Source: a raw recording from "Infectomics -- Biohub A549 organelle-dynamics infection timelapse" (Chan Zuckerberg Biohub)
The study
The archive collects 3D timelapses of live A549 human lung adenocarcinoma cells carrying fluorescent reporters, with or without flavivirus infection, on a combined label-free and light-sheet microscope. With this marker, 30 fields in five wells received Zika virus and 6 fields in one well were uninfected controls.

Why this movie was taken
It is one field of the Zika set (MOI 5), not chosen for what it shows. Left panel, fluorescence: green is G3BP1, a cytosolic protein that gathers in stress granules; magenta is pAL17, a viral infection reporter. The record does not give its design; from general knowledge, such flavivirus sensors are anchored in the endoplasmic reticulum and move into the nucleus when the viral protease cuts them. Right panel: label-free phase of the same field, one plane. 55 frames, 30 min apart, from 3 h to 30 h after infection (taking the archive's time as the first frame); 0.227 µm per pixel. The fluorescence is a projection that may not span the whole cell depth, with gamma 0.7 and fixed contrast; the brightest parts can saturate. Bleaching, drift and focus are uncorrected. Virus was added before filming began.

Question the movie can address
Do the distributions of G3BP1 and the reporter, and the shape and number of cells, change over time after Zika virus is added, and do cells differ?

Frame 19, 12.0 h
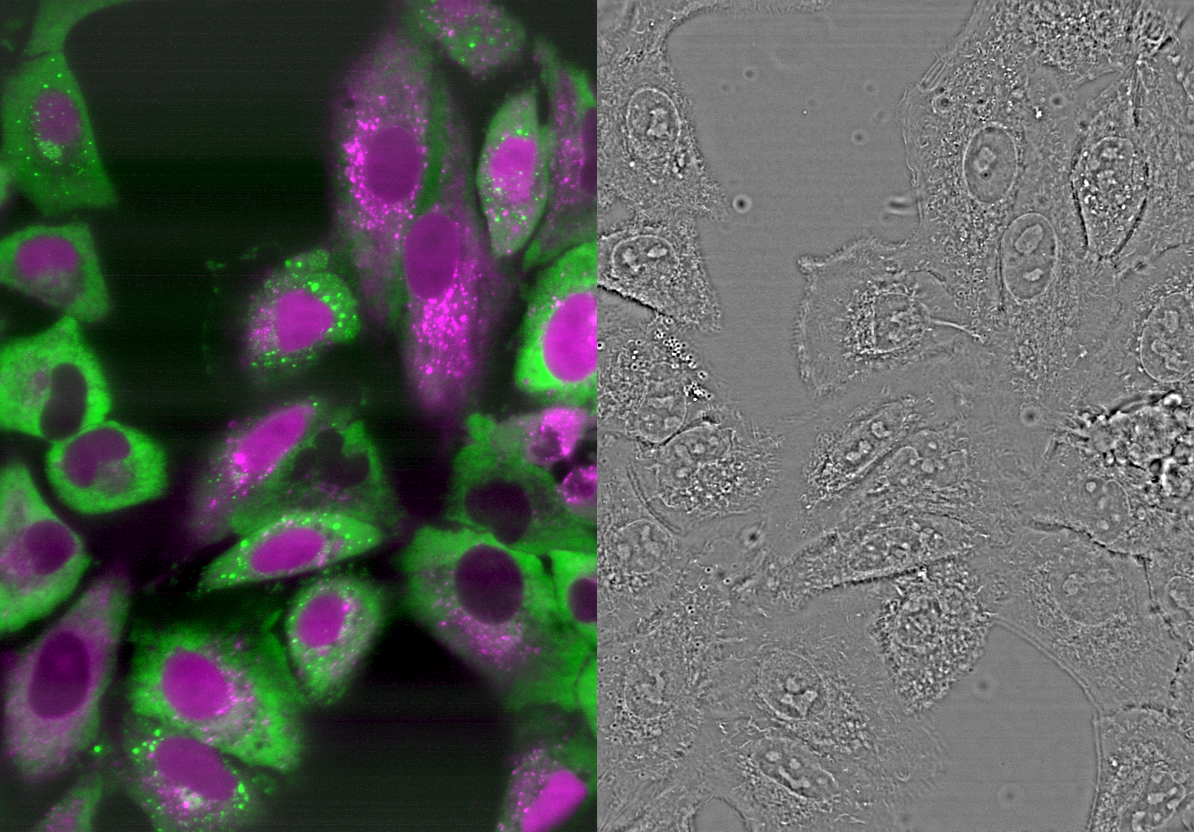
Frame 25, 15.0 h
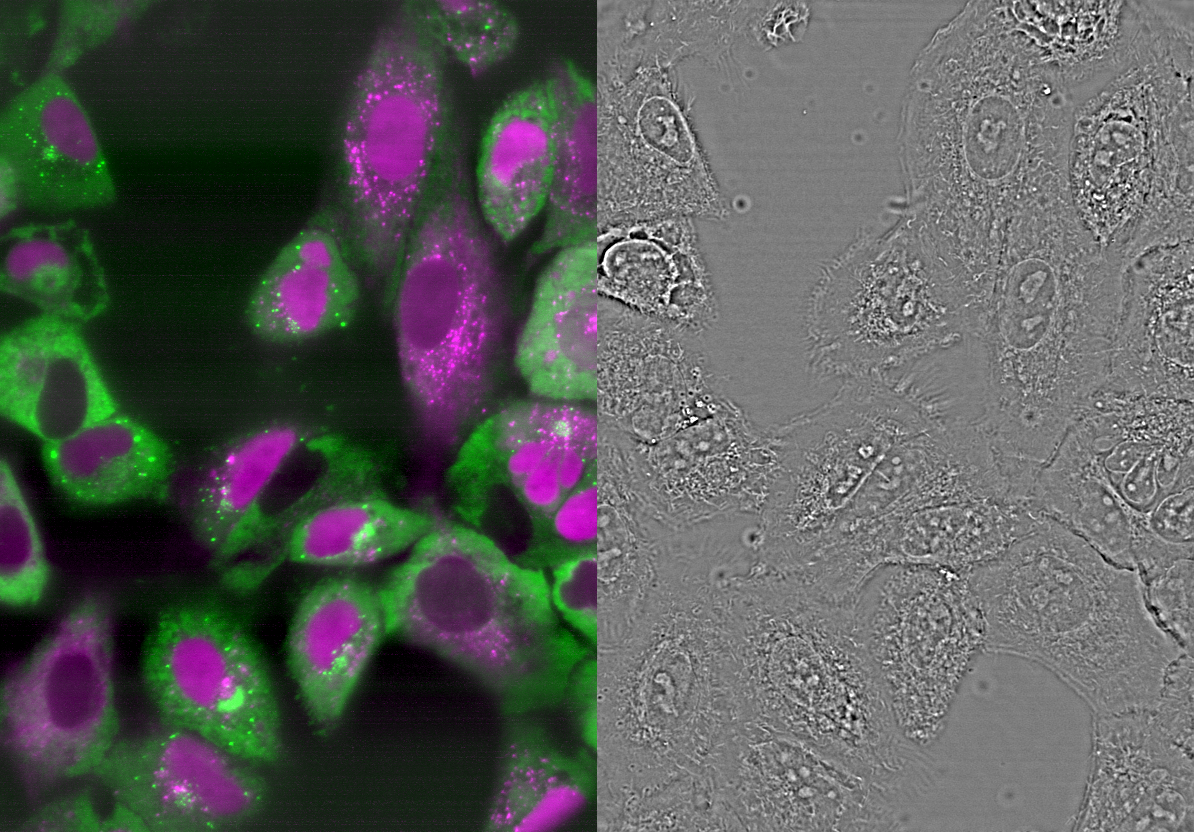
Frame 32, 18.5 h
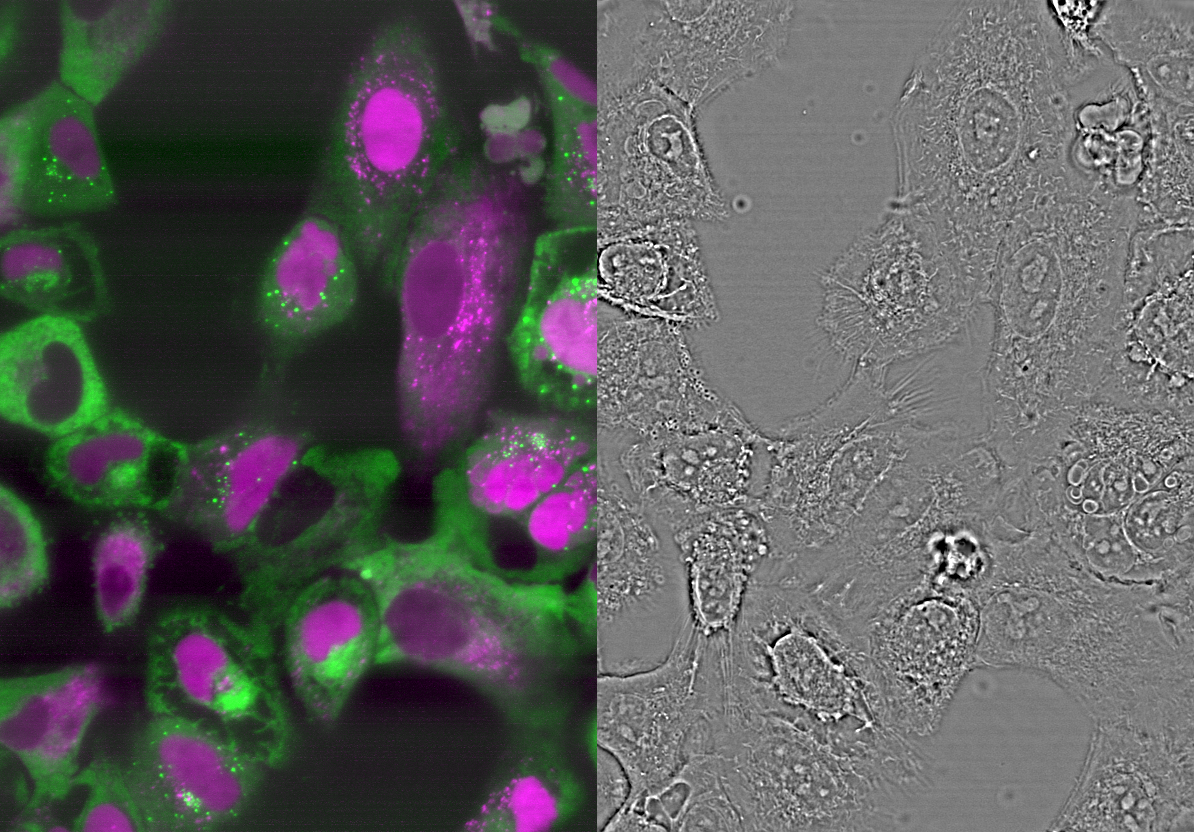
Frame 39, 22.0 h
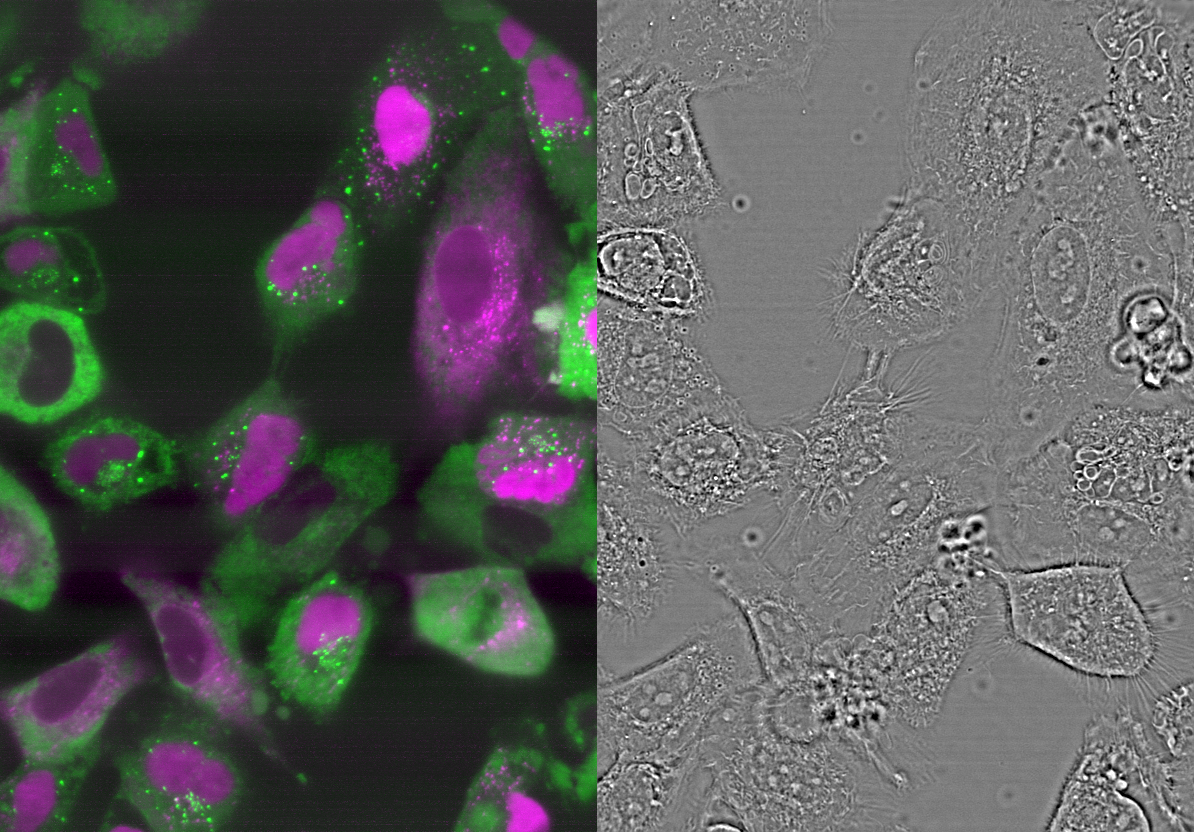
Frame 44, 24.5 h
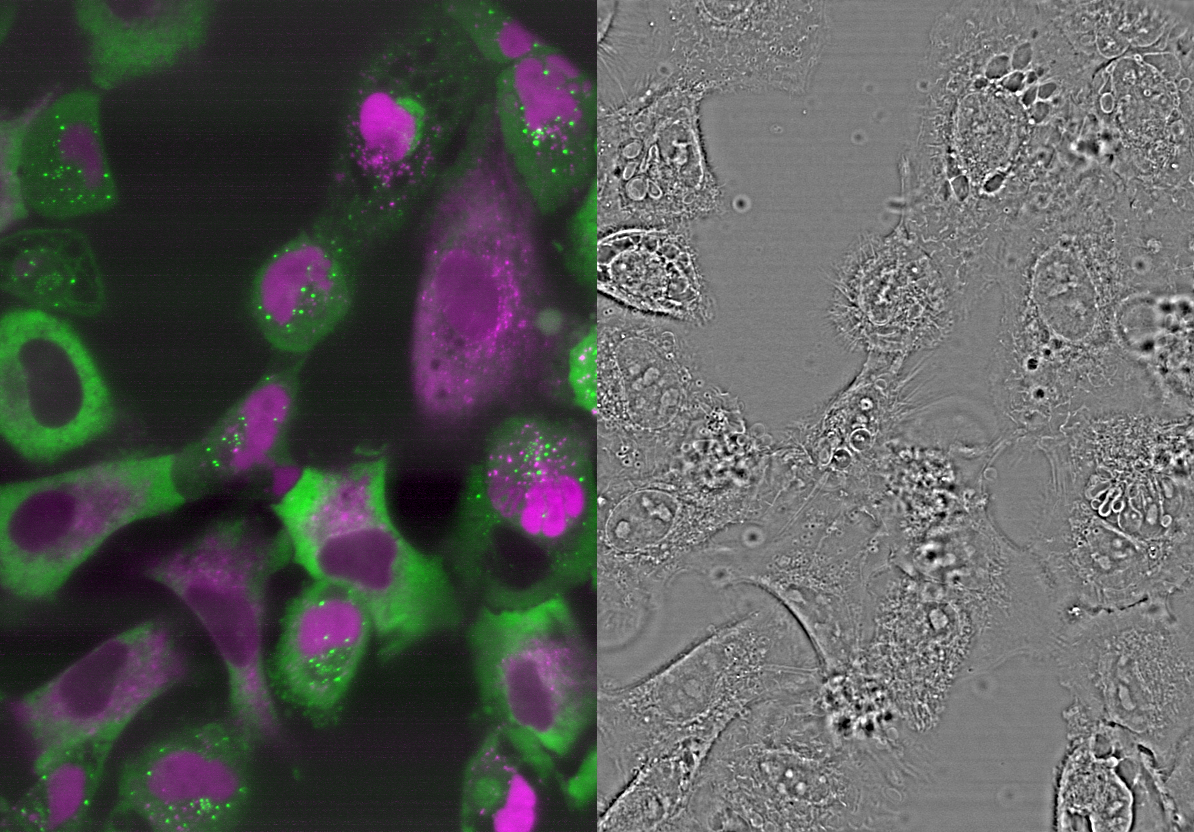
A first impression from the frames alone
G3BP1 assemblies switch state in several cells within about an hour. Seen: between 19.0 and 19.5 h the juxtanuclear G3BP1 patches of two neighbouring cells vanish in the same 30 min. By 20.5 h the left-centre cell has changed from ring- or patch-like G3BP1 to discrete foci, and the dark-nucleus central cell has gone from diffuse to many foci. An earlier shared fading hit two separate cells at 12.5-13.0 h. Known: stress-type condensates exchange with the cytosol and can dissolve in minutes. Inference: cells at different infection stages should not switch together by chance, so a shared input (temperature, medium, light, or signals from dying neighbours) or a focus change may be involved. Disc-like patches turning into foci would also mean that one G3BP1 pool moves between two architectures.

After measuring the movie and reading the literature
Stress-protein patches break into dots, some rebuild
In five cells from three Zika-exposed wells, a bright clump of the stress protein G3BP1 beside the nucleus was lost within half an hour and small dots were seen in its place, and in two of those cells (one field) the clump rebuilt and was lost again; the cause is untested.

What cannot be tested here comes first: no label identifies the patch, no z-stack is available, and one control movie was never viewed. Cause and mechanism are therefore inference.

The first reader saw real changes, but lumped different ones. In the small neighbour cell a juxtanuclear G3BP1 patch falls from 3.9 to 2.0 times the cell median between 19.0 and 19.5 h, while foci go from 0 to 9 on the same site. The upper cell loses its patch in the same interval but is a blebbing body a frame later. The left-centre cell changes gradually. The dark-nucleus cell makes a one-hour burst of foci without a patch. The earlier fading at 13.0 h is partly a focus dip.

Across wells I found six abrupt losses in five cells, at 19.5 to 27.0 h, in D5, B6 and C5; none was found in B5. Foci were counted rising in three of six and judged by eye in three. Two of six share the interval 19.0-19.5 h in different wells, and magenta sharpness falls slightly in all six movies then, so a shared disturbance is not ruled out. Such a coincidence is expected by chance about half the time, and four of six fall elsewhere. The first reader's shared switch is thus not required. Local signals from dying neighbours remain possible: deaths sit beside B and beside the main B6 cell, and my neighbour test was weak.

The point worth following is rebuilding. One tracked B6 cell grows its patch to 8 times the median, drops to 3.0, regrows to 7.4 in 2 h, declines, drops to 1.6 and regrows to 3.7. A second B6 cell appears to do the same in a fixed window. Two other cells did not rebuild while measured and one did so partly.

Could the projection produce this? In part. At the first B6 collapse mean green fell 36% and magenta spots fell from 22 to 13, as movement out of the slab would give; field focus did not change, and the second collapse kept its magenta spots. Small regions clipped at the top of the scale, so peaks are lower bounds. Half-hour sampling cannot resolve the collapse.

In fixed Zika-infected cells G3BP1 sits at replication complexes (PMC6613768), so the patch may be that compartment. Live loss and rebuilding were not found in the papers searched. The deciding experiment is full-depth imaging every 1-2 min with an ER or dsRNA marker and a translation-stress readout.

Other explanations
Shared input or acquisition event (12%): for it, 2 of 6 losses, in different wells, fall in frame 33 to 34, where magenta sharpness drops in all six movies. But any two of six random events sharing one of 18-30 intervals has a chance of about 40-60% (my arithmetic), and 4 of 6 are elsewhere. Field-mean foci steps at frames 33-38 are within 1 SD in D5. The D5 field does have excess synchrony (ratio 2.03 after focus regression, none of 2,000 shuffles as large), as does C5 (1.71, p 0.003); D5's largest steps are mainly at 11.5-13 h and after 28 h.
Local signal from a dying neighbour (18%): A dies beside B; D's burst follows A's death; a neighbour dies beside B6 cell 1 at 24.5-25.0 h, just before its second loss; two adjacent B6 cells gain foci together at frame 28. Against: tile-pair correlation at 30-47 um equals the null in D5 (-0.015 vs -0.017), but this test is weak for rare events. Not excluded.
Focus or movement out of the projected slab (10%): B6 cell 1's first loss comes with a 36% fall in ROI mean green and magenta spots 22 to 13, which favours this; field magenta sharpness did not fall then (+0.02), and the second loss has magenta spots 10 to 10.
Pre-death collapse: right for A, not for B.

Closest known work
Nearest: PMC6613768 (passages opened): fixed Zika-infected Huh7 cells, G3BP1 at dsRNA/NS5 sites and in isolated replication complexes. Same virus and protein; no time-lapse. Left as new: live loss to foci and rebuilding.
PMC10830107 (passages opened): blocking translation initiation in SARS-CoV-2 infection moves viral components from the replication organelle to dispersed G3BP1 condensates. Similar direction; drug-driven, other virus, and G3BP1 is excluded from that organelle, which counts against a direct parallel.
PMC10754076 (passages opened): live imaging of perinuclear flavivirus replication compartments; no G3BP passage found.
PMC13497286 (passages opened): live G3BP1 granule kinetics in coronavirus and alphavirus infection, as population means.
PMC8976915 (passages opened): paracrine granules in uninfected bystanders, relevant to D.
PMC13336449 (passages opened): G3BP1 with flaviviral sfRNA complexes.
PMC12282152 (abstract only): G3BP1 at arterivirus replication sites.
Oscillating stress granules in hepatitis C infection: from memory, not found or read.

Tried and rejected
Automatic patch tracks catch bright cells, edges and dead cells, and controls give tracks too (15 and 10 of at least 4 frames). The abrupt-loss detector gave 21 candidates, most not patch-to-foci by eye, none in controls, but it listed only 3 of the 6 switches and missed B; its negatives are therefore not used. Raw spot counts are nonzero in controls (about 100-270). Tile synchrony test and distance test (same-cell tiles detected, 0.084 vs -0.019 in D5) are reported with their limits. Interpolated or fixed windows make ratios approximate; the A window at frame 35 is the dead body. C5-left foci counts were cut from the output and are not quoted.

